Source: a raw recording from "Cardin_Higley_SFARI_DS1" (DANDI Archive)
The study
MeCP2 regulates gene expression; its loss causes Rett syndrome and its excess MECP2 duplication syndrome. The collection was made to compare large-scale neocortical activity in awake, head-fixed control, MeCP2 knock-down and MeCP2 overexpression mice.

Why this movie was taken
It is one recording of many, not chosen for its content. Male mouse 02, CRISPR MeCP2 overexpression; no stimulus is listed. Dorsal neocortex, both hemispheres from above; widefield GCaMP (470 nm excitation), brighter with pooled activity of many cells, blood-flow corrected by the authors. Left: fluorescence, fixed contrast. Right: dF/F against each pixel's clip mean, -2.9% (black) to +4.1% (white), smoothed. Midline and rear-vein changes are likely residual blood signal; mottling is noise. 200 frames, 0 to 59.7 s, about 0.3 s apart, each averaging 3 raw frames (10 Hz). Every 4th image line used, then interpolated; no motion or bleaching correction. Scale not recorded; view may be rotated or mirrored. Wheel speed (2 s means) was mostly 0-3 cm/s, with 4-6 at 18-22 s and 10 at 26-28 s; face movement stayed within 5-25 on the session's 0-100 scale.

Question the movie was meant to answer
Does cortical fluorescence change over this minute, where and when, is it similar in both hemispheres, and does it relate to running or face movement?

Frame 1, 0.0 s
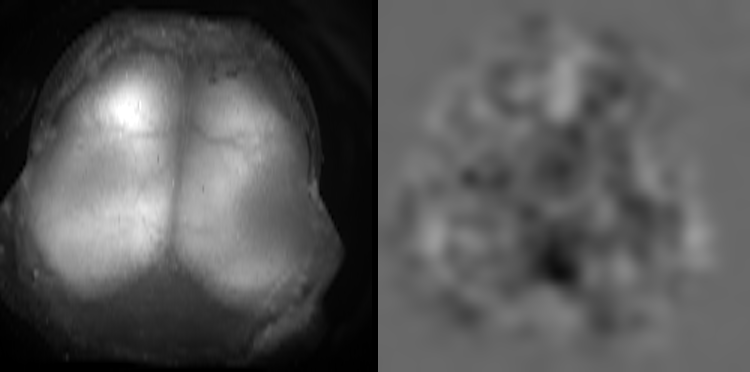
The dorsal neocortex of an awake mouse is being filmed, with both hemispheres meeting at a midline overlain by the dark sagittal sinus and diverging at what is probably the rear. Neurons that fire admit calcium, which binds GCaMP and raises its fluorescence, so each point pools spikes and synaptic activity from many cells and their processes. In other mice, callosal connections and shared thalamic and neuromodulatory input make mirror-image areas rise and fall together, and running or whisking often raises activity broadly. MeCP2 tunes gene expression in these neurons, so its excess could alter excitability or synaptic balance; this single animal can show only its own dynamics.

At this moment the cortex seems to be in a quiet state, close to its average for the minute: dF/F is a weak mottle without clear active areas matched across the midline, apart from faint rises near both posterolateral margins that may be edge effects. The strongest dip lies at the rear midline, where large veins converge, so it probably reflects residual blood signal. The much brighter frontal patch in one hemisphere has no matching dF/F rise, which suggests uneven indicator expression, illumination or window clarity instead of local firing.

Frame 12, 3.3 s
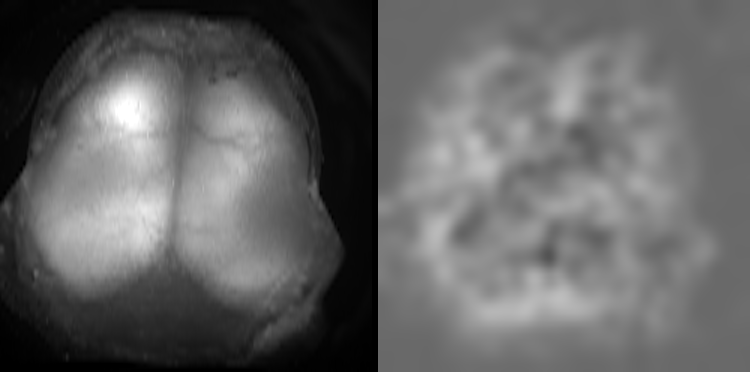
The cortex stays in a low-activity state, with a brief dip and then a weak, diffuse rise shared by both hemispheres. At 0.6 s dF/F falls over medial cortex on both sides and most deeply at the rear midline, where the dip forks along the two rear cortical margins; most of it is gone by 1.2 s. That fork follows the expected course of the sagittal sinus into the transverse sinuses, so this part is probably residual blood signal. The medial dip could include a short drop in shared neuronal activity, but the frames cannot separate the two.

Frontal and lateral cortex sits slightly above average from 1.2 s while mid cortex stays near or below it. At 3.3 s mid and posterior cortex joins, rising about 1% in one 0.3 s step, so nearly all of both hemispheres is mildly bright. A small arousal-linked rise in neuromodulatory drive could do this, but a brighter band behind the cortex (about 2%) points to a non-neuronal contribution. Wheel speed was low, so no running bout explains it.

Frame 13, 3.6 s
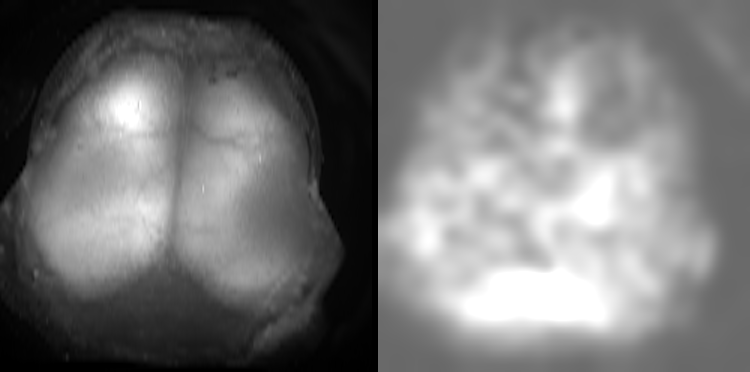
The cortex brightens in both hemispheres within 0.3 s, mostly in its middle and posterior parts, which gain about 2% to reach 3% above average, while frontal cortex gains only about 0.5%. A brief synchronous increase in neuronal firing and synaptic input could raise GCaMP fluorescence this quickly. It is not a clean mirror-image pattern, though, and wheel speed is low, so running does not readily explain it.

The strongest signal is doubtful as cortical activity: it exceeds the +4.1% display limit behind the cortex, over tissue that is probably colliculus, cerebellum or large venous sinuses. Baseline fluorescence there is low, so a small change in blood or scattered light gives a large dF/F. A medial patch in one hemisphere stands about 1% above its mirror site; it lies beside a bright speck that is probably a camera defect, so whether it reports local firing is uncertain. The more modest bilateral rise may include neuronal activity, but a shared optical or hemodynamic change could also produce it.

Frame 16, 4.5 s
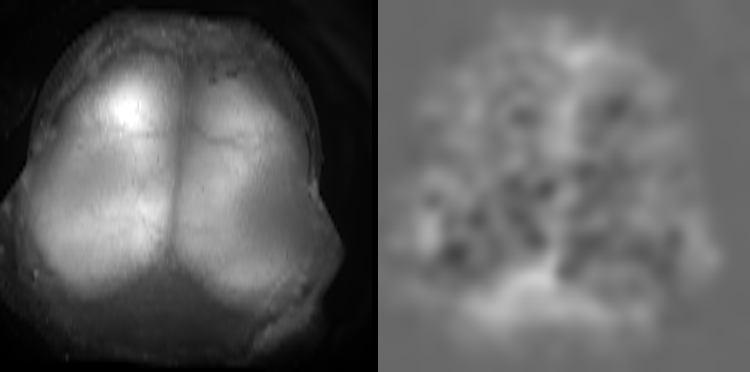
The cortex's shared rise is brief: it remains broad at 3.9 s, falls mostly by 4.2 s, and by 4.5 s mid and posterior cortex in both hemispheres sits near its average for the minute. If neurons produced part of it, their synchronous firing probably subsided by about 3.9 s, after which calcium was cleared and unbound from GCaMP. A fall to half within about 0.6 s suits a fast indicator such as GCaMP6f, which loses half its signal in about 60 ms in vitro at 37 °C [PMC5138832], but the version used here is not stated. The band behind the cortex fades in step, so a common optical or blood-related change could explain much of the event.

What remains at 4.5 s is mainly a midline ridge joining an arch along the rear cortical margins, roughly the venous layout that dipped at 0.6 s. This is probably residual blood signal of opposite sign. The one-sided medial patch is still about 1% above its mirror site at 3.9 s, so it follows the shared rise and local firing remains possible there. Low wheel speed gives no running-related explanation.

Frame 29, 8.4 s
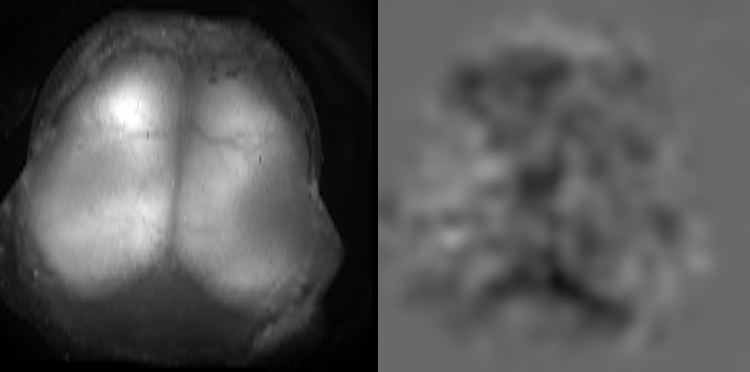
The clearest change is a slow swing in signal over the large rear veins, while the cortex shows only weak, patchy changes. The rear band stays above average until 5.7 s and has faded by 6.6 s. A small dip then appears at the rear midline, reaches about the -2.9% display limit by 7.2 s and extends along both rear margins by 7.8 s. By 8.4 s its core has partly recovered, but the two arms remain. This repeats the forked layout of 0.6 s but builds over more than a second, so a change in blood volume or oxygenation that escaped correction is likely. More blood absorbs more light and would lower fluorescence.

Medial and frontal cortex also dims at 7.2-7.8 s; by 8.4 s the frontal dip is stronger in one hemisphere. Reduced neuronal firing could contribute, but the coincident venous change leaves this uncertain. The mouse is at its calmest here: wheel speed is near zero and face movement at 6-8 s is at the minute's lowest value (5), so a drop in arousal may accompany the dimming.

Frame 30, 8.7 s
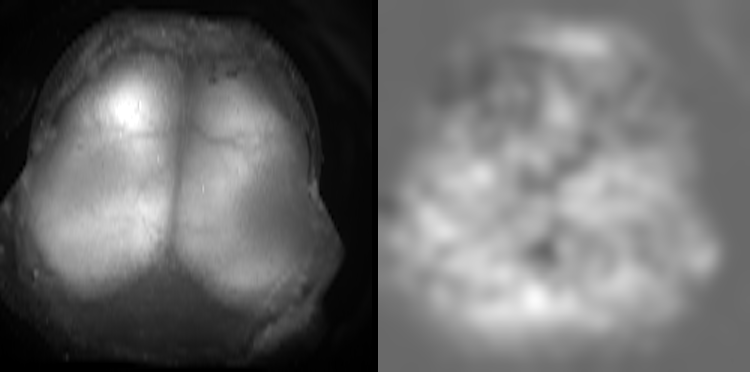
The cortex brightens in both hemispheres within 0.3 s, from near or below average to about 2% above it over most mid and posterior areas. Frontal cortex rises in the same step but only about half as much, so in one hemisphere its lateral part stays slightly below average. This resembles the 3.6 s event in speed and broad layout, so the system may be producing recurring, brief bouts of shared activity, probably through common thalamic or neuromodulatory input and callosal links. Synchronous firing could load GCaMP with calcium this quickly.

Other causes remain open. The strongest rise is again behind the cortex, and a bright strip appears at the front rim, where low baseline fluorescence exaggerates small changes. The dark fork over the rear veins vanishes at the same time, leaving only a small dip just ahead of the rear midline junction, so a blood change or a brightening added over the veins could contribute. A simple lamp flicker fits less well, because it should lift frontal cortex equally. Wheel speed is low (about 2 cm/s), but face movement climbs from 5 to 20 between the 6-8 s and 8-10 s averages, so a small facial movement with its arousal may accompany the rise.

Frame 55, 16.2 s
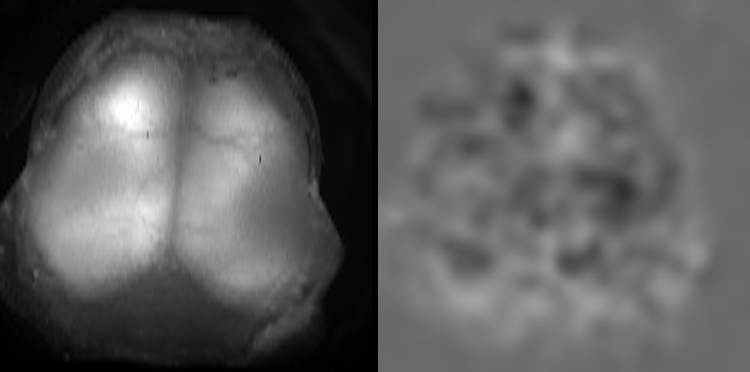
Both hemispheres brighten twice more, once slowly and once abruptly. The 8.7 s event is over by 9.3 s, when the dark venous fork briefly returns. From 9.9 s cortex climbs again with the midline and rear veins, reaching about 2% above average on both sides at 10.8 s and easing by 11.7 s. The frontal midline and an arch along the frontal margin stay brighter still, near or past the display limit until 13.5 s, so the vessels there probably carry a separate, longer residual blood signal.

At 13.8 s mid, posterior and medial cortex jumps by 2% in 0.3 s to about 3% above average, the strongest event so far, while a frontal island on each side stays nearer average. By 15.0 s most of the rise is gone, and at 16.2 s cortex is near or slightly below average. Shared thalamic or neuromodulatory drive could recruit neurons this way; wheel speed stays at 0-3 cm/s, but face movement is moderate throughout (14-20).

The abrupt events at 3.6, 8.7 and 13.8 s lie 5.1 s apart, though the slow rise between the last two breaks a simple rhythm. The medial patch returns mainly on one side at 13.8 s, about 0.8% above its mirror site.

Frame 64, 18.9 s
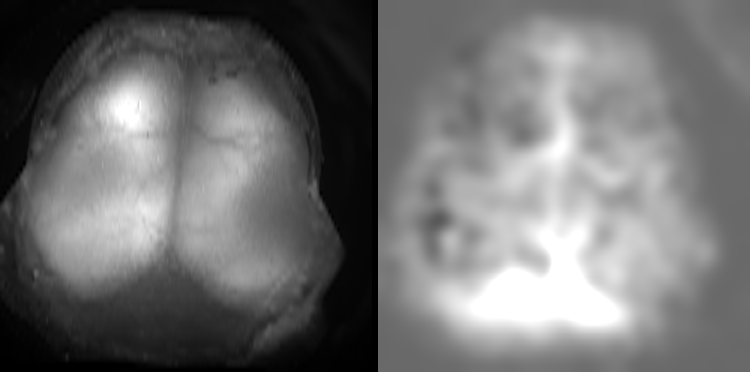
The posterior cortex of both hemispheres brightens together at 17.4 s, after a shallow, widespread dip at 16.8 s that is still clear frontally at 17.1 s. The rise is strongest in matching posterolateral areas, probably including visual cortex, while the lateral frontal cortex of one hemisphere stays below average. Unlike at 3.6 and 8.7 s, the cortex here starts by gaining more than the tissue behind it, making shared neuronal activity more plausible, though by 17.7 s that tissue is again the brightest. The event follows the 13.8 s one by about 3.6 s, which weakens my suggestion of a regular 5.1 s cycle.

By 18.0 s the rise is weaker but broader, and at 18.3 s cortex strengthens again. A different pattern then grows along the midline and rear veins, exceeding the display limit at the rear vein junction from 18.3 s and more widely behind the cortex by 18.9 s; blood that escaped correction probably dominates it. Wheel speed rises to 4-6 cm/s and face movement from 16 to 24 at about 18 s. In other mice, arousal can raise cortical activity before running, but 2 s averages cannot establish that order here.

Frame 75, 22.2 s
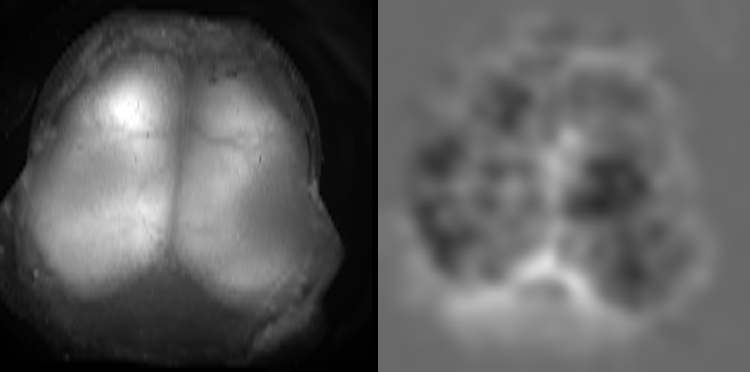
The cortex holds its highest sustained level so far through the 18-22 s movement and then falls below its average for the minute. The rise partly fades by 19.5 s, leaving a ridge over the midline and rear veins, then rebounds at 20.1 s to about 3% across mid and posterior cortex of both hemispheres, while frontal cortex changes less. By 20.4 s it is weaker medially in one hemisphere, though still strong in one posterolateral area; by 21.3-21.6 s much of cortex is nearing average, and by 21.9-22.2 s it is dim on both sides. Shared firing followed by a quieter state could produce this sequence. The dimming is not mirror-symmetric, being deepest medially in one hemisphere and laterally in the other.

The veins stay above average throughout, most strongly at 20.1-20.4 s. Wheel speed is 4-6 cm/s and face movement 23-24 at 18-22 s. In other awake mice, running constricts most dural vessels while pial vessels dilate, arteries quickly and veins more slowly [PMC4181491], so loss of absorbing blood near the surface could brighten the veins here as neurons become active. One bout cannot establish the link.

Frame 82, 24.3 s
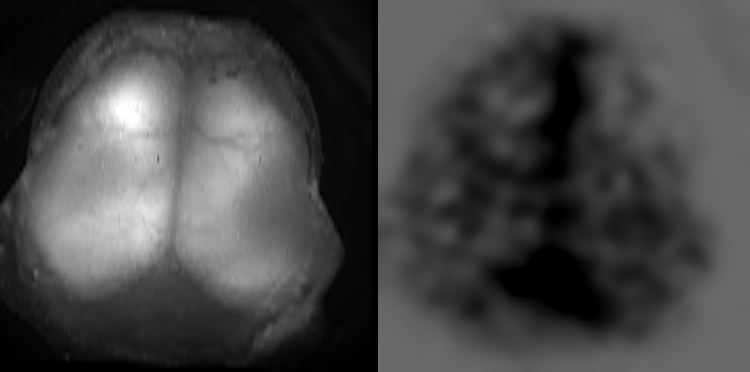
The cortex deepens its dimming and the large veins reverse sign, a change in which blood probably dominates. Through 22.8 s the midline and rear veins stay above average while cortex is only patchily dim. By 23.4 s that bright fork is gone, and dips appear at the rear vein junction and along the frontal midline. Both deepen by 23.7 s, when cortex is about 1.5% below average across both hemispheres, and by 24.3 s the venous dips widen beyond the display limit, the rear one spreading over tissue behind the cortex.

A rise in blood volume that escaped correction would absorb more light and fit this layout. In other mice, running dilates pial arteries quickly and veins more slowly [PMC4181491], so the dip could follow the 18-22 s bout. Lateral frontal cortex on one side is relatively spared. Reduced neuronal firing may contribute to the diffuse dimming: face movement falls from 23 to 7 as the wheel stops at 22-24 s, which points to a calmer state. Neurons and blood cannot be separated here. The faster running comes later, at 26-28 s.

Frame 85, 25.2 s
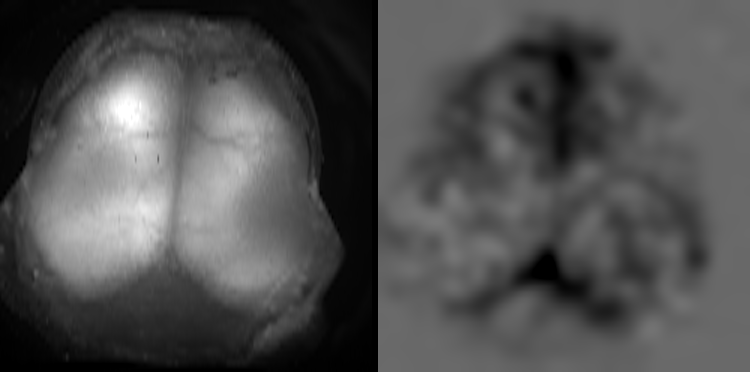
The mid and posterior cortex of both hemispheres recovers from its dimming, while the large veins lag behind. Cortex lifts slightly at 24.6 s, dims again at 24.9 s, then returns within 0.3 s to about its average for the minute. The dips at the rear vein junction and frontal midline shrink but stay near or beyond the display limit, and frontal cortex remains below average on both sides.

This separation suggests that the diffuse cortical dimming and the venous dip have partly different causes. Vessels usually change diameter over a second or more, so the abrupt posterior recovery probably includes renewed neuronal firing, with blood signal clearing more slowly from the veins. The tissue behind the cortex also recovers at 25.2 s, however, so a shared optical change or slight brain movement remains possible.

The recovery comes shortly before the 26-28 s running period, but 2 s speed averages cannot show whether it anticipates movement.

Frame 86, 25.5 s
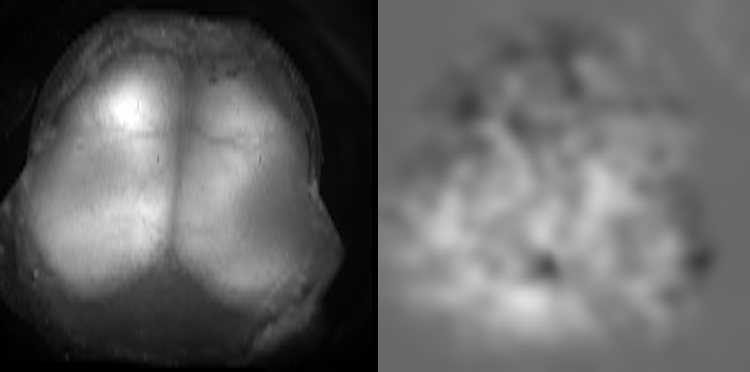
The mid and posterior cortex of both hemispheres brightens together, going from about average to roughly 1-2% above it within 0.3 s, while frontal cortex recovers only to about average. A synchronous burst of neuronal firing, driven by shared thalamic or neuromodulatory input, could load GCaMP this fast. The event closely resembles the one at 8.7 s: frontal cortex rises in the same step but about half as much, a small dip survives near the rear midline junction, and tissue behind the cortex gains most.

The venous fork also nearly vanishes in this single step. That is fast for vessels returning to their resting diameter, so it weakens my suggestion at 25.2 s that blood signal was clearing slowly from the veins. A brightening shared by cortex and veins, from scattered fluorescence or another optical change, may have been added on top of a dip that is still there.

The rise comes just before the 26-28 s running average, so arousal or early movement could contribute, but their order remains unresolved.

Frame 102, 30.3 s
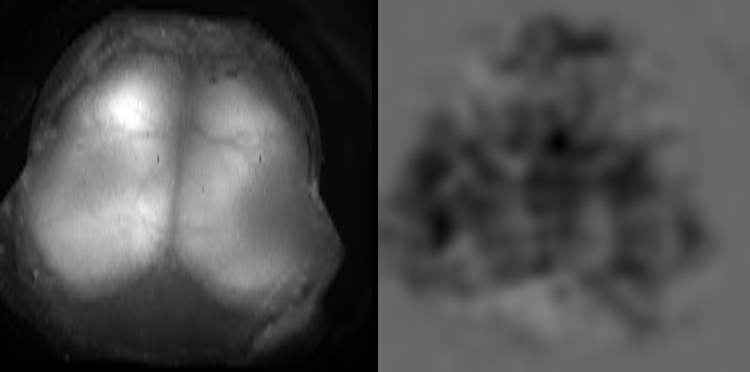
The cortex brightens in both hemispheres during the fastest running of the minute (about 10 cm/s at 26-28 s, with face movement at its highest, 25), then falls below its average. At 25.8 s the 25.5 s rise has largely collapsed and the deep dip at the rear vein junction is back, so that dip had been masked for 0.3 s by a brightening added over it. The dip disappears at 26.1 s, and a new broad rise starts at 26.7 s and holds at about 2% until 27.9 s. Running-linked arousal, through cholinergic, noradrenergic and thalamic input, could recruit cortical neurons this widely. The rear veins exceed the display limit from 26.7 s and the midline brightens with them. In other mice most dural vessels constrict during running [PMC4181491] and even calcium-insensitive GFP brightens about 1% at its onset [PMC12119086], so blood probably adds to this rise.

By 28.8 s lateral cortex is already dim on both sides while the venous fork stays bright; the fork has largely faded by 30.3 s, when dimming covers most of both hemispheres. Cortex and veins therefore have partly separate time courses. Reduced firing or delayed vessel dilation could cause the dimming. A similar rise and dip accompanied the 18-22 s bout, which strengthens the link to movement without separating neurons from blood.

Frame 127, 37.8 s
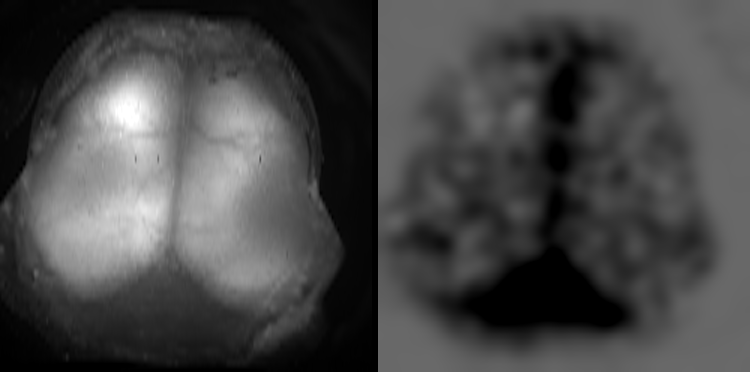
The rear veins undergo their longest dip so far, and blood probably dominates it. The midline and vein junction first darken at 31.5-31.8 s. Mid and posterior cortex of both hemispheres then jumps from 1.4% below average to 0.5% above it at 32.1 s and peaks at 1.3% at 32.4 s, possibly another brief bout of shared firing, although the tissue behind the cortex rises most and the junction core is still dark until 32.7 s. Face movement rises from 8 to 20 between the 30-32 s and 32-34 s averages while the wheel stays at 2 cm/s or less.

By 33.3-33.9 s posterior cortex is about 1% below average with only the vein junction clearly bright. By 35.4 s a new dip passes the display limit at the junction and along parts of the midline, then widens over the tissue behind the cortex and is still there at 37.8 s, while cortex on both sides stays about 1.5% below average.

A dip held for over two seconds suits a rise in venous blood volume better than a burst or pause in firing. Reduced firing may contribute to the cortical dimming, since face movement is low (11 then 9). Fast running ended about 7 s earlier, which weakens my link between such dips and running.

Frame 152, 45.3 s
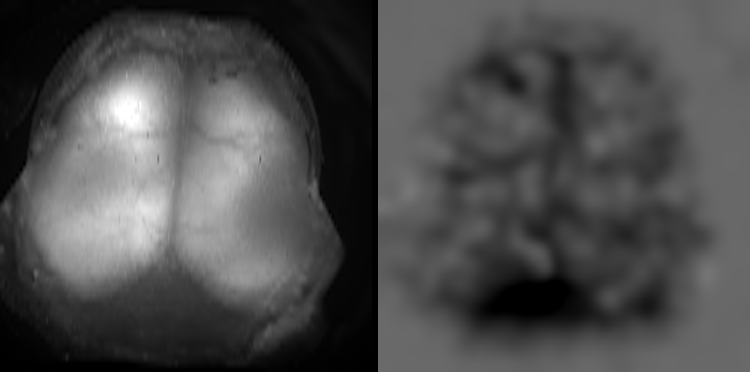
The cortex leaves its long dip and produces two shared rises with another deep venous dip between them. At 38.1 s mid and posterior cortex of both hemispheres jumps 1.5% in 0.3 s from well below average, peaking about 0.8% above it at 38.4 s, as the rear venous dip shrinks sharply in the same step; the frontal midline stays dark. Cortex falls below average again by 39.6 s. By 42.0 s the vein junction and midline are back at the display limit, with both hemispheres about 1% dim.

At 42.3 s the sequence repeats: cortex jumps 1.4%, peaks near 0.6% above average at 42.6 s and holds through 42.9 s, when parts of the tissue behind it and the frontal midline are below average. That separation makes a uniform optical change less likely and shared firing more plausible. Both jumps fall in periods of more face movement (19 at 38-40 s and 23 at 42-44 s, against 9-10 before each), with the wheel near 2 cm/s, so brief facial movement with arousal may drive them.

By 44.1 s most of the rise is gone, leaving a small bright focus at the vein junction beside a dark band. By 45.3 s that band passes the display limit and cortex is diffusely dim as face movement falls to 7. A blood change is more likely than brain displacement, because the brain stays in place.

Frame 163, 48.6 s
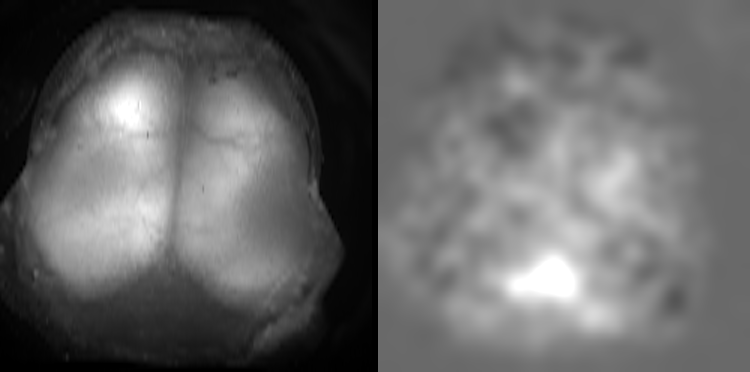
The large rear veins swing from a deep dip to a strong rise, with faster shared fluctuations in cortex on top. At 45.9 s the dip widens across both sides of the vein junction and along the midline, and the bright edge seen at 45.3 s is gone, as expected if blood volume rises in the veins. Deep dips have come near 24, 31.6, 36-38, 42 and 46 s, about 4-7 s apart. Vasomotion in awake mice peaks near 0.1 Hz and is weakest in veins [PMC12361817], so it explains this poorly.

Between 46.5 and 46.8 s the midline dip mostly disappears as mid and posterior cortex rises about 1% to slightly above average on both sides, too abruptly for vessel diameter alone; brief shared firing or an optical change may contribute. Cortex dims again at 47.4 s and is near average at 48.0 s. By 48.6 s both hemispheres are 1-2% above average, with one stronger mid-cortical patch unmatched across the midline, while the vein junction exceeds the display limit. Wheel speed is about 1 cm/s, but face movement rises from 7 at 44-46 s to 20 and then 24, so these rises again come with a more active face.

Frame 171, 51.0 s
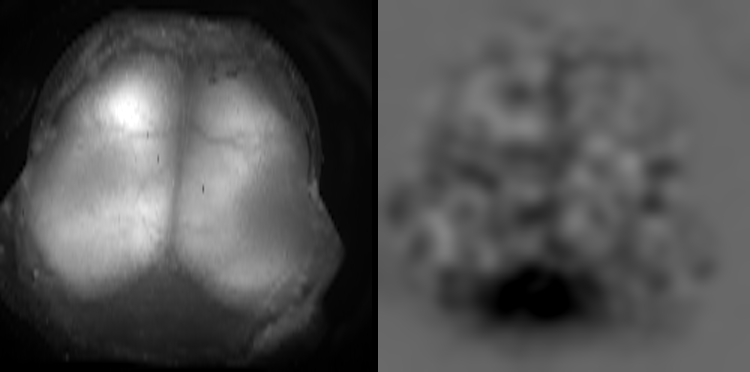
The large rear veins swing from their strong rise into another deep dip, while the cortex returns to near its average. At 48.9 s the mid-cortical patch persists and a fainter one appears at roughly the mirror position in the other hemisphere, which makes brief bilateral firing, perhaps through callosal links, somewhat more plausible than at 48.6 s. Both are gone by 49.5 s, when posterior cortex is slightly dim.

A small bright focus then remains at the vein junction at 49.8-50.1 s, ahead of a faint dark band. That band deepens by 50.7 s and passes the display limit by 51.0 s, spreading over tissue behind the cortex while most of the cortex stays patchy and near average. The same order, focus then dip, occurred at 33.9-35.4 s and 44.1-45.3 s, so a recurring blood-volume change fits better than a pause in firing.

This dip comes about 5 s after the last, within the spacing of the earlier ones. It begins as face movement drops from 24 at 48-50 s to 11 at 50-52 s with the wheel still, so it may follow a return to a calmer state.

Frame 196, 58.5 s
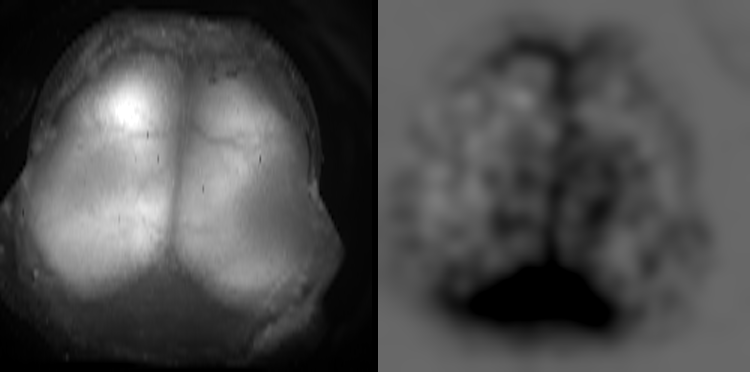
The large rear veins go through another cycle of dip, recovery and deeper dip, with blood probably dominating, while the cortex follows partly. At 51.6-51.9 s the dip spreads along both rear margins and up the midline, and cortex is about 1% below average; at 52.2 s cortex is already closer to average while the rear dip persists, which argues against a pause in firing as the dip's main cause. At 53.1 s mid and posterior cortex jumps 1.2% in 0.3 s, and by 53.4 s it is about 0.8% above average on both sides with the venous dip gone, possibly brief shared firing. Face movement rises from 11 to 17 for this period. The cortex is near or below average by 54.6 s, when a small bright focus lies at the vein junction ahead of a faint dark band, the same order that preceded the last two deep dips.

The dip returns by 55.5-56.1 s and is very broad by 57.3 s, with both hemispheres about 1.5% dim while face movement falls to 10 and then 7. At 58.5 s the veins remain dark as cortex partly recovers, less so medially in one hemisphere. The last three dips are 5-6 s apart, so slow vascular oscillation is possible, but they also track how still the face is. Wheel speed is low.

